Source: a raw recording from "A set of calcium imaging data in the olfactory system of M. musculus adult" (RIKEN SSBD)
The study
In vivo two-photon GCaMP imaging at several stages of the adult mouse olfactory system, comparing activity under different nasal airflow (natural breathing, artificial sniffing, continuous flow) and odors at several dilutions.

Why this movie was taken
It is one trial of a series on benzaldehyde/ethyl hexanoate mixtures, recorded with periodic or continuous airflow. Here the file label gives mixture 'EHXbz' 1:10000 (proportions unknown) and continuous airflow; the odor itself may be pulsed. The cells are mitral/tufted cells, inferred to be dendrites in glomeruli. GCaMP (variant not recorded) brightens when calcium rises. Both panels show the same 509 x 24 µm strip, 0.66 µm per pixel. Top: fluorescence in gray. Bottom: dF/F against the mean of 41-46 s, blurred: black no change, red +30%, yellow +80%, white +150% or more, blue -25%, cyan -50%. The 188 frames are 0.106 s apart, each the mean of 3 scans, covering 41.0-60.8 s of a 315 s recording. Stimulus times are not recorded; onset of the first of six presentations, about 48 s, is inferred from signal timing in sampled trials of the series. Motion and bleaching are not corrected.

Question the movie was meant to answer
Does mitral/tufted cell fluorescence change around the inferred odor time under continuous airflow, and if so where, when and in which direction?

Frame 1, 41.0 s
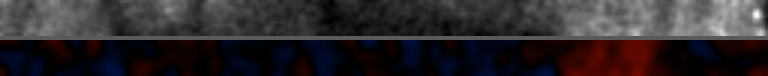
Mitral and tufted cells carry the olfactory bulb's output. Each usually sends one apical dendrite into a single glomerulus, where its tuft receives glutamate from the axons of sensory neurons that all express the same odorant receptor. Periglomerular and granule cells inhibit them, so an odor can raise or lower their firing. Calcium enters their dendrites with spikes and synaptic input, and GCaMP reports it, smoothed over fractions of a second or longer. Sensory neurons in mice also respond to airflow pressure, so nasal flow alone can drive this circuit; continuous flow removes the imposed sniff rhythm, and the trial asks what the odor mixture then does to these cells.

The cells are now in their pre-odor state, about 7 s before the inferred onset, and are not silent. GCaMP fluorescence is strongest in neuropil toward one end of the strip, beyond a dark gap, and weak in the middle, which probably reflects dendrite density and expression as well as resting calcium. Just inside that gap, a patch about 60 µm wide, the size of a glomerulus, sits roughly 10% above its baseline mean, while the brightest neuropil across the gap is at its mean. The patch's dendrites are probably sharing a spontaneous or airflow-driven calcium rise, though tissue motion is possible. Elsewhere, the weak mottling of both signs is compatible with noise.

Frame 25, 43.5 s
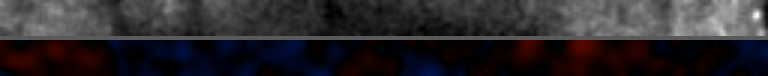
The dendrites in the glomerulus-sized patch are fluctuating together without odor. Their calcium signal stays raised until about 41.5 s, falls to about 7% below its mean by 42.9 s, jumps to roughly +9% at 43.1-43.2 s and is already fading at 43.5 s. The second rise also takes in the dimmer neuropil on the patch's inner side, so about 90 µm rises together. The brightest neuropil beyond the dark gap does not follow and structures stay in register, which makes shared calcium activity more likely than sideways motion; a small shift in depth could still contribute.

In other work, mitral and tufted cells are coupled by chemical routes and by connexin-36 gap junctions (PMC12637039), and bursting external tufted cells can synchronize a glomerulus. That coupling, driven spontaneously or by airflow-sensitive sensory input, probably explains these shared swings. Two rises do not establish a rhythm.

At the opposite end, a weaker patch is slightly raised at 43.5 s, by about 5%, but it has flickered in both directions. Any odor response must exceed this moving baseline.

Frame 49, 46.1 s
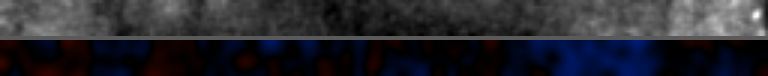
The dendrites of the fluctuating territory have relaxed from their shared calcium rise and are mostly staying low. Their signal falls below its mean by 43.6 s, reaches about -6% at 44.2 s, recovers briefly to +5% at 44.6 s and at 46.1 s sits about 6-7% low across the territory, while the brightest neuropil beyond the dark gap stays within about 4% of baseline. No comparable rise is evident near 45.2 s, where a regular two-second cycle would put one, and the 44.6 s rise is early and small, so irregular bursts now fit better than a rhythm. The dip need not mean inhibition: the reference mean includes the earlier rises, so fewer bursts and calcium clearance would suffice.

The opposite-end patch rises again, to about +5% at 45.2 s, and loses this by 45.5 s without the first territory following, which suggests locally driven activity rather than one bulb-wide input. A brief opposing change of only 2-4% at 44.4 s, with dim middle tissue up and brighter ends down, may be noise or a small depth movement. With the inferred odor still about 2 s away, this remains baseline activity.

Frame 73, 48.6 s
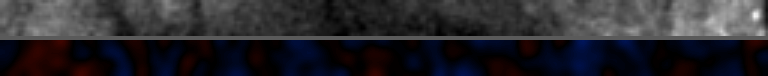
The fluctuating territory is still bursting by itself, while no glomerulus shows a clear odor response yet, although the inferred onset, about 48 s, has just passed. Its dendrites rise together to about +7% at 46.3 s, sink to about -9% at 47.1 s, then jump within 0.3 s to roughly +10% at 47.5 s, the largest rise so far, with a smaller one near 47.9 s. The brightest unit across the dark gap stays within a few percent of baseline throughout, so this is local activity, possibly spontaneous bursting or airflow-driven input, and not a bulb-wide rhythm.

The opposite-end patch is low at 46.9 s, about 6% up at 47.7 s, low again at 48.0-48.2 s and slightly raised at 48.6 s. The dim middle rises by about 3% at 48.2 s as that end falls. Changes this small and fast, in opposite directions along the strip, may include depth motion or noise, which weakens my earlier reading of this end as locally driven activity.

Odor arrival, receptor transduction and GCaMP's rise all add delay, and the onset itself is uncertain, so the absence of a response so far does not show that these glomeruli are insensitive.

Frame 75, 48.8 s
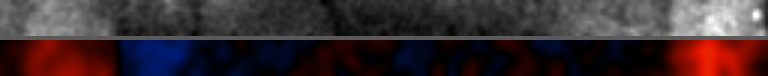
The mitral/tufted dendrites are now probably starting their odor response, in two separate glomerulus-sized units. The brightest unit, beyond the dark gap from the fluctuating territory and quiet until now, goes from baseline at 48.7 s to about +20% on average and +30% at its strongest at 48.8 s, and the opposite-end patch, about 430 µm away, reaches roughly +15%. Each rise fills a territory about 60 µm wide with an abrupt edge, while the middle and the fluctuating territory stay near baseline. Both exceed these units' own earlier swings of a few percent, and they did not rise together so clearly before; simultaneous onset points to shared input, most simply sensory neurons of two receptor types driven by the mixture. The opposite-end patch's sharp borders support its being a glomerular unit after all.

Neuropil bordering that patch falls to about -8 to -10%. Periglomerular or other interneurons may be suppressing its tonic firing, or its sensory drive may be falling. The dip is already visible at 48.7 s, before the clear rises, so inhibition triggered by them is not established. Motion or a baseline fluctuation remains possible until the dip persists.

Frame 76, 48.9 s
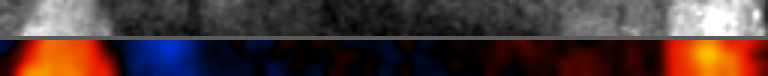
The mitral/tufted dendrites of both units are now in a steep calcium rise that far exceeds the baseline swings, so an odor response is much more secure. In about 0.1 s the brightest unit climbs from roughly +20% to nearly +50% on average, up to about +70% near its center, and the opposite-end unit from about +15% to +40%, with +50% or more at its strongest. Both brighten within nearly fixed borders, as expected if sensory axons drive each glomerulus's tufts and recurrent excitation synchronizes them; sideways motion would not raise both together. A sharp onset evidently does not need an imposed sniff.

The neuropil bordering the opposite-end unit keeps falling, to about -12% on average and -20% at its lowest, over a territory some 50 µm wide. Its persistence makes noise less likely and suppression of tonic activity more likely. Lateral inhibition through periglomerular, short-axon or granule cells could do this, as could odor reducing that glomerulus's own sensory input; in other mice, suppressed mitral/tufted calcium was nearly always matched by reduced glutamate onto the same glomerulus, which favors the second (PMC8059884). Most of the middle remains near baseline, so the response is selective.

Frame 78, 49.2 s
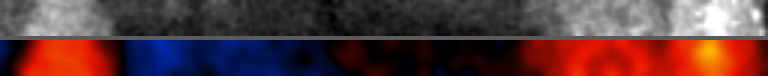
The fluctuating territory's mitral/tufted dendrites join the response about 0.2 s after the first two units. This neuropil, which had shown only swings of about 10% and was at baseline as the early units started, reaches roughly +15% at 49.0 s and +25% on average, locally about +30%, at 49.2 s. It rises across some 90 µm, large for one glomerulus, so two may be involved. The rise is not strongest beside the dark gap and does not sweep in from the neighboring unit, which favors later sensory drive, perhaps through less sensitive receptors, over spreading excitation; release from inhibition remains possible.

The first two units peak at 49.0 s, near +55% on average and +75-80% at their strongest, then drop to about +30-40% in the opposite-end unit and +40%, up to +65%, in the brightest unit. Feedback inhibition from periglomerular cells or falling sensory drive could cut their initial burst short, but one frame of decline is not yet adaptation.

Suppression persists beside the opposite-end unit and extends weakly, at about -7%, into the next territory toward the middle, so the response is less restricted than I described.

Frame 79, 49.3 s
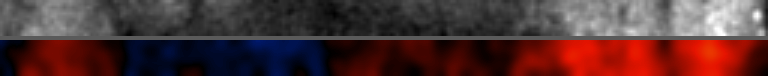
The two early units are now diverging from the later territory: the mitral/tufted dendrites of the opposite-end unit are rapidly losing their calcium signal, from about +30% to +11%, and the brightest unit eases from about +40% to +25%, with roughly +35% at its strongest. The later territory holds near +23%. A second frame of decline in both early units supports a brief initial burst that then weakens, and the differing time courses argue against one global brightness change.

Feedback inhibition from periglomerular cells, depression and presynaptic inhibition of sensory terminals, or a short odor pulse probably cuts the drive, to different degrees in each glomerulus. The fall is steep for calcium clearance plus GCaMP decay, but structures stay in register, so motion need not be invoked.

The dim middle, over more than 100 µm, now rises by about 6%, beyond its earlier noise of about 1%, and may be joining weakly with a longer delay. Suppression beside the opposite-end unit weakens to about -3%, while neuropil farther toward the middle dips to about -5%. Because it does not follow the unit's fall closely, inhibition from that unit alone remains unproven.

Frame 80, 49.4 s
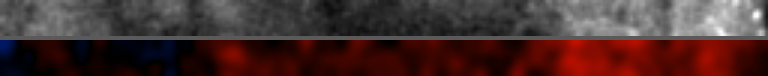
The odor-excited mitral/tufted dendrites are now losing calcium signal in all three strongly responding populations. The brightest unit falls from about +25% to +14%, the later territory eases from +23% to about +16%, and the opposite-end unit returns nearly to baseline. The late starter is still declining more slowly, so the timing difference survives, but its plateau was too brief to support sustained drive. Waning sensory input and feedback inhibition probably end the first burst together.

Activity meanwhile spreads to weaker, slower glomerular territories. The neuropil suppressed beside the opposite-end unit returns to baseline, and the next territory toward the middle, which had dipped to about -5%, rises to +7%, up to +15% at its strongest. The dim middle stays about 7% up over more than 100 µm. Delayed sensory drive through other receptors, or release from inhibition, could explain this. Dim tissue rising as brighter ends fall resembles the pre-odor pattern at 44.4 s, but that change was about half as large and lasted about a frame, so depth motion is a weaker explanation here, though not excluded.

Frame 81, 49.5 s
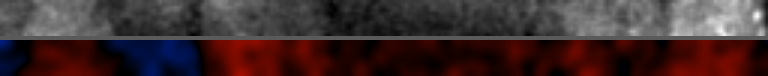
The mitral/tufted dendrites of the late-starting territory are now losing their odor signal, falling from about +16% to +6%, while the brightest unit holds at roughly +11%. The territory began later but its response was also brief, as expected if feedback inhibition or weakening sensory drive ends each glomerulus's burst on its own schedule.

At the opposite end, the early unit rebounds slightly, to about +6-9%, the neuropil beside it drops again to about -6%, and the next territory toward the middle reaches +11% on average, up to +18%. Each change fills its territory up to an abrupt border, so sideways motion explains it poorly. The returning dip, as the early unit begins to brighten again, supports real suppression linked to the same input. The newly raised territory dipped during the first burst and now stands well outside its pre-odor range of about 4% either way, for a second frame, so a delayed response or rebound from inhibition is more likely than fluctuation. The dim middle remains slightly raised, at about +4%.

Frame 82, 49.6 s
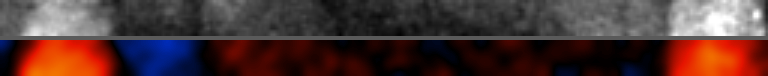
The mitral/tufted dendrites of the two early units are firing a second, synchronous burst, so the decline after 49.0 s ended a burst rather than the odor response, as I had implied. In about 0.1 s, both units climb from roughly +10% to +35%, with about +50% at their strongest, within the same borders as before and about 0.7 s after their first onset. Joint re-ignition some 430 µm apart favors a shared drive over independent recovery from local inhibition. Residual breathing, airflow or odor-delivery fluctuations could pace the sensory neurons, or a bulb-wide rhythm could; two bursts do not establish a period.

The neuropil beside the opposite-end unit falls to about -10%, locally -15%, while its neighbor surges, which strengthens selective suppression and argues against a global brightness artifact. The late-starting territory remains near baseline, consistent with its earlier lag. The next territory toward the middle falls back to about +7%, so its rise was delayed but not sustained.

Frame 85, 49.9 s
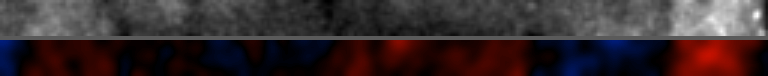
The mitral/tufted dendrites of the two early units are ending their second burst, again faster in the opposite-end unit. Both peak near 49.7 s, at about +40% on average and +50-60% at their strongest, below and roughly 0.6 s after the first peak. By 49.9 s the opposite-end unit has fallen to about +5%, while the brightest unit keeps about +15%, near +20-25% at its center. This difference occurred after the first burst too, so it probably reflects how sensory drive and feedback inhibition end activity in each glomerulus.

The late-starting territory does not join, drifting to about -3% when its earlier lag would predict a rise. Its input may have depressed or been inhibited, so my view that lag explained its silence at 49.6 s is weakened.

The suppressed neuropil is about 10% down at 49.7 s and 7% down at 49.8 s, then returns to baseline as the burst ends, as at 49.4 s, and the next territory again dips, to about -5%, late in the burst. That fits inhibition or lost drive tied to the bursts. The dim middle rises again to about +5-6%, as it did after the first burst, so it probably responds weakly at a later phase, though depth motion is not excluded.

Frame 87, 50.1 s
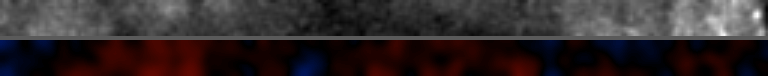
The mitral/tufted dendrites of both early units have now ended their second burst, and the neuropil beside the opposite-end unit rises modestly in their place. The brightest unit drops from about +15% to +7% at 50.0 s and near baseline at 50.1 s, while the opposite-end unit sits around baseline, slightly below at its outer edge.

The previously suppressed neuropil passes baseline to about +4% and then +8%, up to an abrupt far border. It had also returned from its dip as the first burst waned at 49.4 s, but only to baseline, so its activity looks roughly opposite in phase to the bursts and now overshoots. Rebound after burst-linked inhibition could explain this, as could tonic sensory input returning. The middle stays near +3-5% without matching this rise, which makes depth motion alone less likely, though not excluded.

The late-starting territory dips to about -4%, then recovers to baseline; it shows no delayed second burst.

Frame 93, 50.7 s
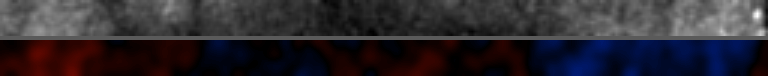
The brightest unit's mitral/tufted dendrites have passed from bursting into an undershoot. Their signal slips below baseline at 50.2 s and reaches about -6% by 50.6-50.7 s, lower than at any time before odor. Inhibition following the bursts, depressed sensory input or an afterhyperpolarization could explain this. Bleaching alone would not be expected to appear so abruptly.

The late-starting territory briefly rises to about +5-6% at 50.2-50.3 s, locally +12%, right up to the dark gap. This comes about 0.6 s after the early units' second onset, so it could be a weak delayed response, but it is no larger than the same territory's pre-odor bursts. By 50.5 s it sits near -5% and stays there through 50.7 s, again within its ordinary range.

The opposite-end unit climbs to about +7-8% at 50.7 s without its former partner, weakening a shared pacemaker, although this only slightly exceeds its pre-odor flicker. Its neighboring neuropil remains about 3-4% raised, so their opposition is not fixed.

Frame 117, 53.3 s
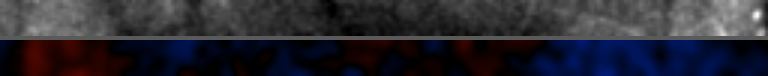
The mitral/tufted dendrites show no further strong joint burst; weaker activity appears in one territory at a time. The opposite-end unit falls from about +8% to baseline by 51.0 s, stays near there, then returns to about +6% at 53.3 s. The brightest unit remains about 5% below its mean throughout, so its undershoot after the bursts lasts for seconds.

The late-starting territory rises alone twice, to about +7% at 52.2 s and again at 52.9-53.0 s, with dips of about 6-9% before and after. Each time it fills its 90 µm territory and stops at the dark gap, so sideways motion or spillover explains it poorly, though a depth shift may contribute. With no early-unit burst before either rise, my idea that it follows them at a lag weakens.

Sensory drive has probably weakened, through odor ending or adaptation, leaving each glomerulus to its own excitation and inhibition. These lone rises match the same territory's pre-odor bursts in size, so they need not be odor-driven.

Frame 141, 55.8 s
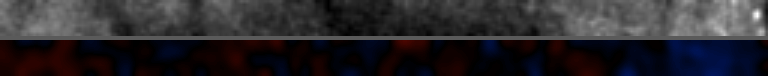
The mitral/tufted dendrites have settled into weak, unsynchronized activity, with no sign of another odor burst. The opposite-end unit loses its rise by 53.5 s and stays near baseline, reaching perhaps +3% at 55.8 s. The late-starting territory hovers near baseline, then bursts alone to about +9% at 54.2-54.3 s, falls to about -4% at 54.6 s and makes only small swings afterwards. This is the size of its pre-odor bursts, so it looks like resumed ongoing activity rather than a delayed odor response.

The brightest unit beyond the dark gap does not share these rises and stays about 4% low, so the two still behave as separate units. It was quiet and close to its mean before odor, so its deficit dates from the end of its second burst. Lingering inhibition or depressed sensory input could hold it there; some bleaching may add to it, but a gradual loss would not explain the step. The territory second from the opposite-end unit dips to about -5% only near 54.1 s, too briefly to establish suppression.

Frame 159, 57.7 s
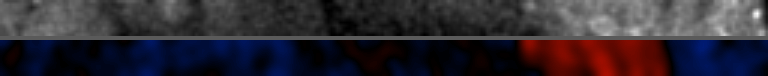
The mitral/tufted dendrites of the late-starting territory have just fired together again, more strongly than in their recent fluctuations. Their signal rises slightly at 56.2 s, falls to about -8% at 56.8 s and is still just below baseline at 57.4 s. By 57.7 s it reaches about +13% on average, nearly +20% at its strongest, across the whole 90-95 µm territory, up to the dark gap. The brightest unit beyond the gap stays about 5% low, so a global change or spillover explains this poorly, though a local depth shift could add to it.

About 9 s after response onset, this is probably a local burst, started by spontaneous, residual or airflow-driven sensory input and synchronized by recurrent excitation. An odor-offset response or rebound from inhibition is possible, but offset time is unknown. It slightly exceeds the largest pre-odor burst of this territory, about +10% at 47.5 s, so it is best read as the same independent bursting.

The opposite-end unit reaches only about +3-4% near 56.8-57.1 s, then fades without joining.

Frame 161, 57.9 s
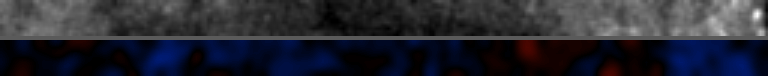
The mitral/tufted dendrites of the late-starting territory have already ended their lone burst. Their calcium signal roughly halves, from about +13% to +7%, between 57.7 and 57.8 s, and by 57.9 s most of the territory is near baseline. Nearly the whole territory falls within 0.2 s, so the burst was brief and shared, which fits a volley of excitation cut short, perhaps by periglomerular inhibition, better than renewed steady odor drive. That is quick for calcium clearance plus GCaMP decay, so a small depth shift may have added to the rise and fall, but no sideways movement accompanies them.

A strip at the territory's edge toward the middle keeps about +5%, perhaps a few slower dendrites or a second glomerulus, though one frame of such weak signal could be noise. The brightest unit beyond the dark gap stays about 6-7% low throughout, neither joining nor rebounding, so the two units still show no sign of driving each other.

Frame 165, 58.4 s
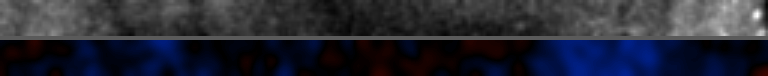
The mitral/tufted dendrites of the late-starting territory have gone from bursting to a shared undershoot. Their signal hovers about 2% below baseline at 58.0-58.2 s, then sinks to about -5% at 58.3 s and -9% at 58.4 s across nearly the whole territory up to the dark gap. Dips also followed this population's rises at 50.3 and 52.9 s, so post-burst inhibition by periglomerular cells, or a pause in tonic firing, is plausible. A dip also preceded the latest burst, however, so ongoing fluctuation remains possible. The brightest unit does not share the fall and drifts to about -3%, which argues against a global change; the middle barely changes.

The raised strip at the territory's inner edge lasts through 58.2 s at about +3%, making noise less likely than I suggested, and then sinks only slightly below baseline. It may hold partly separate dendrites, but it has otherwise followed the territory's swings.

The opposite-end unit flickers to about +4-5% at 58.0 s and again near 58.3 s, then fades, while its neighboring neuropil stays about 5% low.

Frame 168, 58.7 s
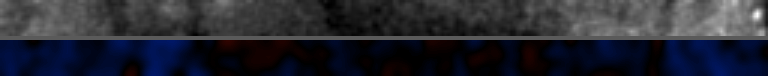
The mitral/tufted dendrites of the late-starting territory have come out of their shared undershoot. They stay about 8% low through 58.6 s, then return to about -2% within about 0.1 s, across nearly the whole territory up to the dark gap. The dip thus lasted about 0.3-0.4 s, plausible for transient periglomerular inhibition or a pause in tonic firing. The abrupt shared recovery suggests that spiking resumed together, since a rise can be faster than GCaMP's decay, but a depth shift could contribute.

The brightest unit moves the other way, from about -3% at 58.4 s to -6 or -7% from 58.5 s onward, so its drift toward baseline did not last and the two units remain independent. The opposite-end unit also sinks to about -6% by 58.6 s and stays low beside its still slightly low neighboring neuropil. With no burst anywhere, these modest dips are probably baseline fluctuation, added in the brightest unit to its lasting deficit after the odor bursts, rather than renewed odor-driven inhibition.

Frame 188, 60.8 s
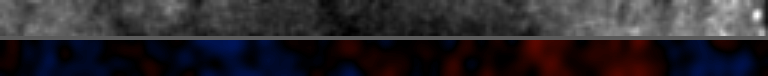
The mitral/tufted dendrites of the late-starting territory keep bursting by themselves about 10-12 s after response onset. They climb from just below baseline at 58.7 s to about +10% at 58.9-59.0 s, fall to -7% by 59.4 s, rise to about +7% at 59.9 s and reach +5% again at 60.8 s. The repeated rise and undershoot could reflect bursts ended by periglomerular inhibition, although a breathing-linked depth shift could mimic them. These latest rises are about 1 s apart, but earlier gaps ranged from under 1 to over 2 s, so no stable rhythm is established. The inner-edge strip rises with this population each time, weakening my view that it is a separate group.

The brightest unit stays about 5% low and the opposite-end unit returns to weak flicker, so neither repeats its odor bursts.

Overall, continuous airflow permitted a fast, selective response: two units averaged about +55% at their peak, a third territory followed, and a second burst occurred in the early two. Suppression beside the opposite-end unit accompanied both bursts, and the middle rose weakly afterwards. Later activity resembles the late territory's pre-odor bursting, and one trial cannot tie it to odor.

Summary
Odorant receptor neurons excite mitral/tufted dendrites in glomeruli, while local interneurons can shape their timing. Before odor, one territory about 90 µm wide, just inside the dark gap, swung together by about 10% either way, with rises near 41.3, 43.2, 46.3 and 47.5 s. The brightest unit across the gap and the opposite-end unit stayed within a few percent of their means.

From 48.8 s these two units, about 430 µm apart, brightened together, peaking at 49.0 s near +55% on average and +75-80% at their strongest. The fluctuating territory followed about 0.2 s later, to about +25% at 49.2-49.3 s. The two early units burst again from 49.6 s, peaking near +40% on average at 49.7 s, and were quiet by 50.1 s. Neuropil beside the opposite-end unit fell by about 10-13% during both bursts and overshot afterwards. The dim middle rose weakly, by about 5-7%, after each burst. Later, the brightest unit stayed about 5% low, while the fluctuating territory burst alone, most strongly at 57.7 s.

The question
The movie answers where, when and in which direction fluorescence changed, and less directly whether odor caused it. Two sharply bordered units rose from 48.8 s, about 0.8 s after the inferred onset, far above their pre-odor swings; a third territory and, weakly, the middle followed, while one neighboring territory fell. Structures stayed within about a micrometer of their places, so sideways motion does not explain this; depth motion is uncorrected. Two other trials of the series in the same strip, one continuous with the other mixture and one periodic, show the same units rising within about 0.2 s of the same time, which supports a stimulus-locked response. Onset was itself inferred from signal timing and there is no blank, so odor causation is probable but not proven. Late rises of the fluctuating territory are close to its pre-odor bursts.

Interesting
1. The two early units burst together twice, with peaks about 0.64 s apart, without imposed sniffing. The gap is the same in the other two trials, including the periodic one with a sniff every 0.6 s. That favors a shared external pace, such as odor delivery or residual airflow, over chance, but a circuit rhythm remains possible. Record nasal flow, respiration and odor concentration, and compare the remaining presentations.

2. Neuropil beside the opposite-end unit dimmed during both bursts. It did so in the other continuous trial too, and in the periodic trial its sniff-locked rises vanished for about 1.3 s. I am fairly confident in the suppression, less so in its cause. Lateral inhibition is possible, but in other mice suppressed mitral/tufted calcium was nearly always matched by reduced glutamate input (PMC8059884). Image glutamate and sensory terminals there, and block GABA receptors locally.

3. The fluctuating territory joined about 0.2 s late, missed the early units' second burst, yet burst alone before and after odor. It may have less sensitive receptor input and stronger intrinsic or airflow-driven bursting. Confidence is good for its independence, low for mechanism. Test each odor alone across dilutions, plus blank and no-airflow trials, with its sensory axons imaged.

